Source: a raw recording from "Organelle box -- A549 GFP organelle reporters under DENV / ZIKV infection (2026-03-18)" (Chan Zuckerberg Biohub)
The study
Live A549 human lung adenocarcinoma cells, each well carrying one GFP-tagged organelle marker, were imaged in 3D on a spinning-disk confocal in two uninfected wells, one Dengue-infected well and one Zika-infected well, so that organelles can be compared across conditions over time.

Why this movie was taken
It is one of 18 uninfected control fields for this marker (wells A6 and B6); this field is in well B6. Left panel: GFP-tagged RAB11A, marking recycling endosomes, as a maximum projection that may not span the cells' whole depth, reduced in size, gamma 0.7, brightest parts may saturate. Right panel: label-free phase of the same field, one plane, reconstructed from brightfield. There are only 4 frames, at 0, 6, 12 and 18 h after the first; in the infected wells, filming began a few hours after virus was added (exact delay and dose not given). Scale 0.353 µm per pixel. Cells can move, divide or detach unseen between frames. Contrast is fixed; bleaching, drift and focus are not corrected. Fields of one well may overlap and are not independent replicates. The field was not chosen for what it shows.

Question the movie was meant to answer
Without virus, how do the RAB11A signal and the cells look over 18 h, and what, if anything, changes?

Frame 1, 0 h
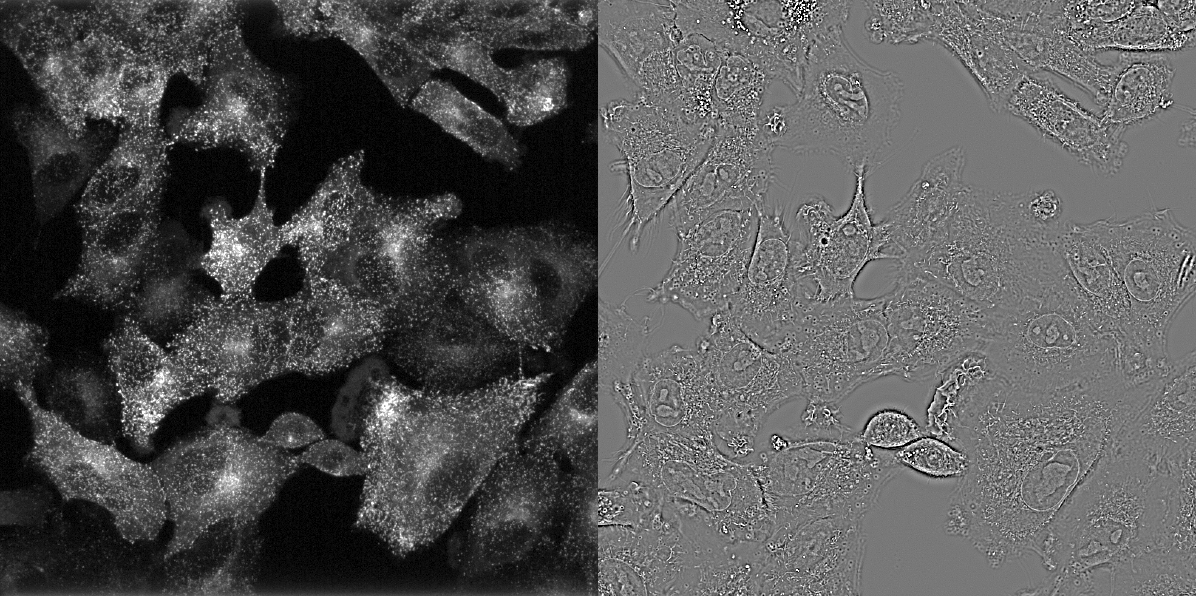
These A549 cells hold their membrane-recycling system in its usual arrangement, and this uninfected field gives the baseline against which Dengue and Zika wells can be compared. In other cells, RAB11A in its GTP-bound form sits on recycling endosomes and recruits adaptors and motors. These carry internalised receptors and integrins along microtubules and actin, back to the plasma membrane, often through a perinuclear compartment near the centrosome [PMC10323252]. GDP-bound RAB11A can be extracted into the cytosol, so GFP reports both vesicles and a diffuse pool.

Both parts of this arrangement are visible now: well-labelled cells hold from about ninety to over three hundred resolvable RAB11A puncta out to their margins, plus a denser cluster beside a darker nucleus, probably the pericentriolar recycling compartment. Some puncta crowd at cell tips, and others lie within the thin process that the central cell extends toward its neighbour, consistent with membrane supply to or retrieval from the edge. One still frame cannot give direction. Dimmer neighbours look hazier, through lower expression or a different depth.

Phase shows mostly flat, spread cells with clear nuclei and nucleoli, in a patchy layer with roughly a sixth of the area still open to move into. Two compact, adjoining cells with moderate RAB11A signal could be recent daughters or poorly attached cells; a shrivelled body beside them is probably dying, so some loss occurs without virus.

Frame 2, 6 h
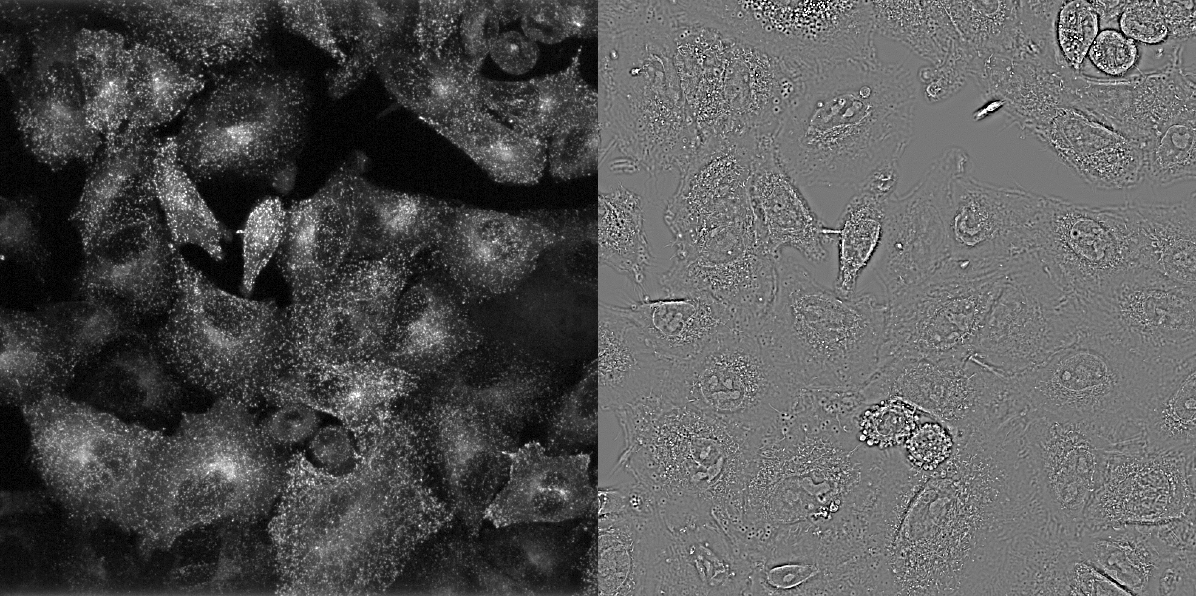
The uninfected layer is closing its gaps as cells spread and rearrange, with open area falling from about 16% to 7%, while RAB11A recycling keeps its two-part organisation. Three large cells can be matched to 0 h by position, nucleus and neighbours. Two adjoining ones keep their juxtanuclear clusters and nearly the same RAB11A signal, but the biggest dims by about a fifth without losing puncta density. Dimming is therefore uneven from cell to cell, which argues against bleaching or focus as its only cause; flattening or expression could contribute.

The central cell's process is gone. Two narrow, punctate cells now lie nearby, one with a short RAB11A-bright stub pointing at the other along a straight, roughly 8 µm link seen in phase. This could be a cytokinetic bridge between its daughters, where RAB11 vesicles gather before abscission in other cells [PMC3310825], or a retraction fibre between migrating neighbours; six hours is too long to tell.

The compact pair, lying in the same place, has not spread but become round, coarsely granular and blebbed, with hazy RAB11A near the field average. That weakens the recent-daughters idea, since daughters usually flatten within hours, and favours poor attachment or stress. Among three smooth, compact cells elsewhere at the layer's edge, one is round with its brightest RAB11A in a single spot and no clear nuclear outline, as in mitosis, though loose attachment remains possible.

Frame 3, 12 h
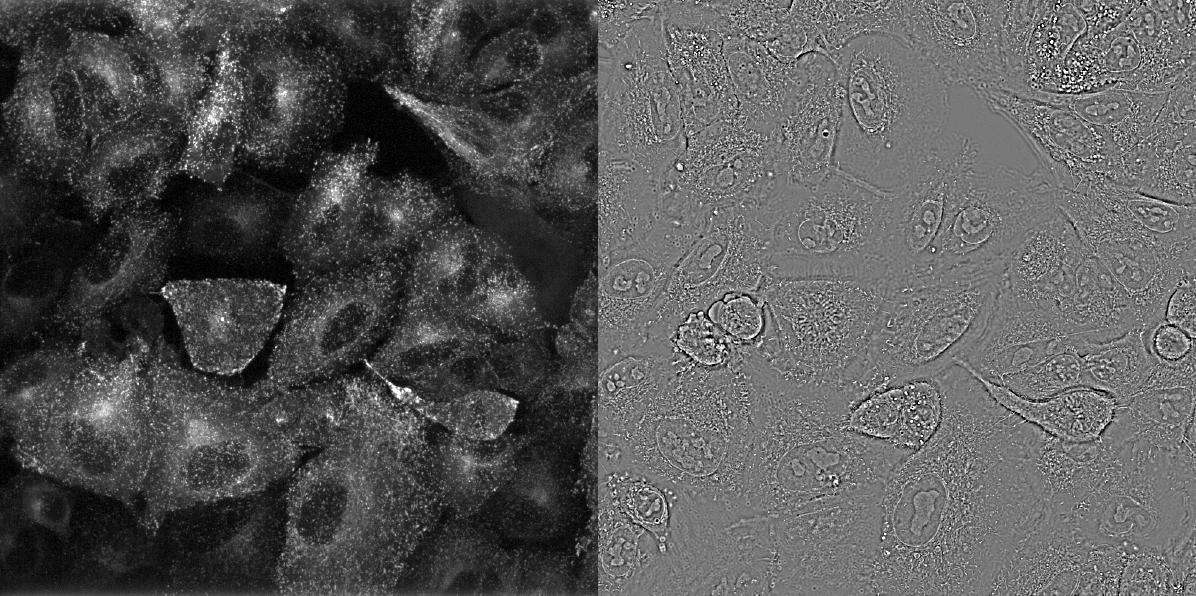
The uninfected cells keep spreading and trading places, and the layer is now nearly continuous, with about 2% still open. A dim, flat cell with a clear nucleus in phase occupies the space near the two narrow cells, so darkness in the RAB11A channel partly means low expression rather than bare substrate. The largest gap has narrowed but remains open.

Recycling endosomes follow cell shape. A wedge-shaped cell crowds RAB11A at its corners and margin while keeping a central cluster; its straight edges stand back from its neighbours, and neither channel shows its nucleus, so it may be pulling in, perhaps toward mitosis. A tailed cell packs RAB11A more densely into its thin process than into its body. RAB11 recycles integrins in migrating cells [PMC10323252], which could explain this crowding, but the tail may also be retracting. The same cell's body shows a bar-like figure that excludes RAB11A and lacks a nuclear outline, possibly condensed chromosomes of a dividing cell. Neither cell can be traced securely from 6 h.

The smooth trio is gone, with spread cells there now, which fits respreading after division or movement away. Where the granular pair lay at 6 h, a two-lobed granular body with similar RAB11A signal is now flatter, so those cells have probably survived in place. A different rounded, blebbing pair lies about 75 µm away with less than half the field's mean RAB11A; it probably arose from dim cells and may be dying. The three cells followed from 0 h retain peripheral puncta, and the adjoining two keep juxtanuclear clusters, arguing against general collapse of recycling.

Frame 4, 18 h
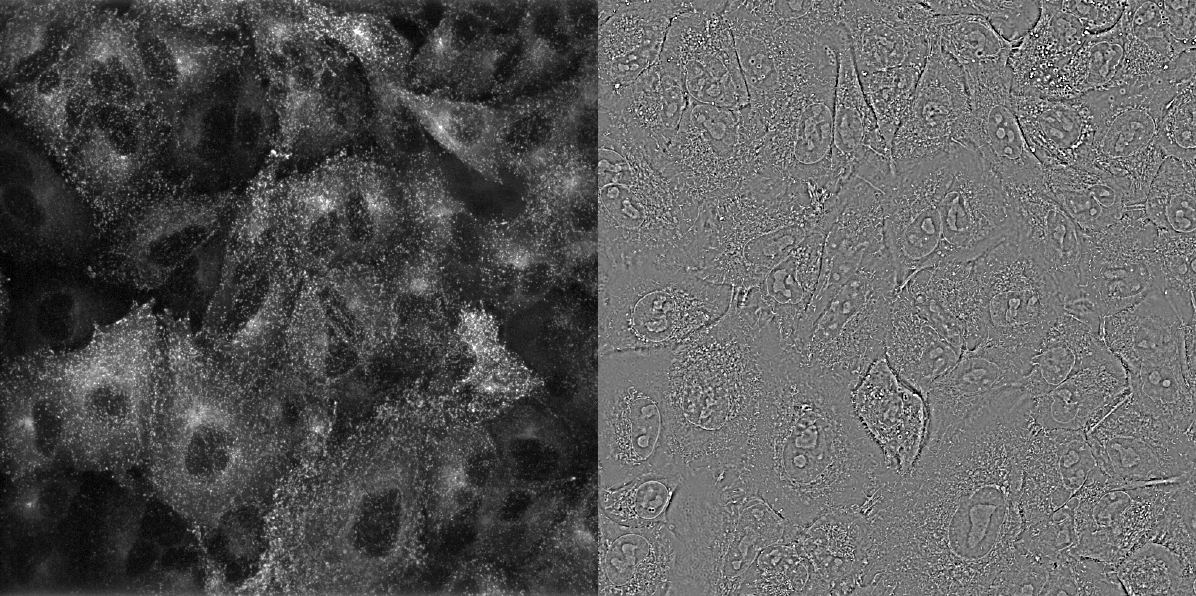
The uninfected cells have closed nearly all the remaining open space, including the largest gap, while keeping the same two-part recycling system. Near that former gap, the two adjoining nuclei seen at 12 h each keep a separate RAB11A cluster. Two such clusters, with a line of puncta between the nuclei, were already there at 6 h, so these are more likely two lasting neighbours than one binucleate cell. The two adjoining cells followed from 0 h also keep their clusters and roughly their original RAB11A signal, while their biggest neighbour has dimmed by about a third. The compartment therefore persists as cells rearrange.

The wedge shape and thin tail are gone. Near the tailed cell's old site lies an angular patch densely packed with RAB11A, over cytoplasm that phase shows as flat and ending at a cell border; it could be that cell or a daughter after respreading, but identity is unproven. One of the followed cells has a ragged edge carrying puncta against a dim neighbour, consistent with local membrane traffic at a protruding or retracting edge.

The rounded, RAB11A-poor pair has disappeared, probably detached, respread or moved away. The granular body at the original pair's site is now a pointed, flatter shape with RAB11A near the field average, so it has probably persisted rather than died. Nuclei recognisable in phase have risen from about thirty at 0 h to about fifty, which fits proliferation, though cells may also have entered. Over 18 h, healthy-looking cells show crowding, shape change and uneven GFP levels without virus, but no general collapse or clumping of recycling endosomes.

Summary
In other cells, RAB11A recycling endosomes return internalised receptors and integrins to the surface, using microtubule and actin motors, often through a perinuclear compartment [PMC10323252]. These uninfected A549 cells show an arrangement that fits this route in all four frames: scattered puncta reaching the margins and, in many cells, a denser cluster beside the nucleus. Two adjoining cells that can be followed throughout keep their clusters for 18 h.

At 0 h the layer was patchy, and one cell sent a RAB11A-containing process toward its neighbour. By 6 h that process was gone, and two narrow cells lay nearby, joined by a straight link that may be a cytokinetic bridge. At 12 h the layer was nearly continuous; a wedge-shaped cell and a tailed cell had crowded RAB11A at their corners and tail, and the tailed cell may have been in mitosis. By 18 h those shapes had gone and almost all space had closed.

Compact cells came and went. One granular pair probably stayed in place and flattened, while a separate, RAB11A-poor blebbing pair appeared only at 12 h. Spreading, migration and probably division together closed the layer; recognisable nuclei rose from about thirty to about fifty, but no division was followed from start to finish, and most individual cells cannot be tracked across six hours.

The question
Partly answered. Without virus, the two-part RAB11A pattern persists from 0 to 18 h with no general collapse or clumping, while open space falls from about 16% to 7%, 2% and below 1%. GFP level varies strongly between neighbours throughout. Mean field signal does not fall; it rises slightly as cells fill the gaps. The contrast of typical puncta, however, falls by about 14%, and by about 6 to 17% in three other uninfected fields from both wells, so a mild loss of punctum contrast belongs to the baseline. Two followed cells hold their mean signal within about a tenth while a larger one dims by about a third; flattening, expression, bleaching and focus cannot be separated, so the movie does not show whether RAB11A abundance changes. Granular or blebbing compact cells appear from 6 h, so that appearance alone does not indicate infection. Frames six hours apart reveal neither endosome movement nor recycling rate, and a few fields cannot represent both wells.

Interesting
1. RAB11A crowds at the corners of the wedge-shaped cell and in the tail of another (12 h). This could be integrin delivery to protrusions, retrieval during retraction, or simply thicker cytoplasm. The wedge shows no nucleus and the tailed cell has a bar-like figure that excludes RAB11A, so either may be entering or in mitosis. The crowding is clear, its cause uncertain. Minute-scale imaging with a cytosolic volume marker, labelled integrin and a DNA dye would separate these.

2. A granular pair with ordinary RAB11A signal at 6 h is followed in the same place by a two-lobed granular body at 12 h and a flatter, pointed one at 18 h. These may be stressed cells that recover rather than die. Confidence is moderate, since frames are six hours apart. Frequent imaging with annexin V and a membrane-permeability dye would test this.

3. The two narrow cells at 6 h share a straight link about 8 µm long, with a RAB11A-bright stub at one end. It could be a cytokinetic bridge, where RAB11 endosomes support abscission in other cells [PMC3310825], or a retraction fibre. The link is clear, its nature unknown. A membrane dye, a midbody marker and filming through mitosis would decide.

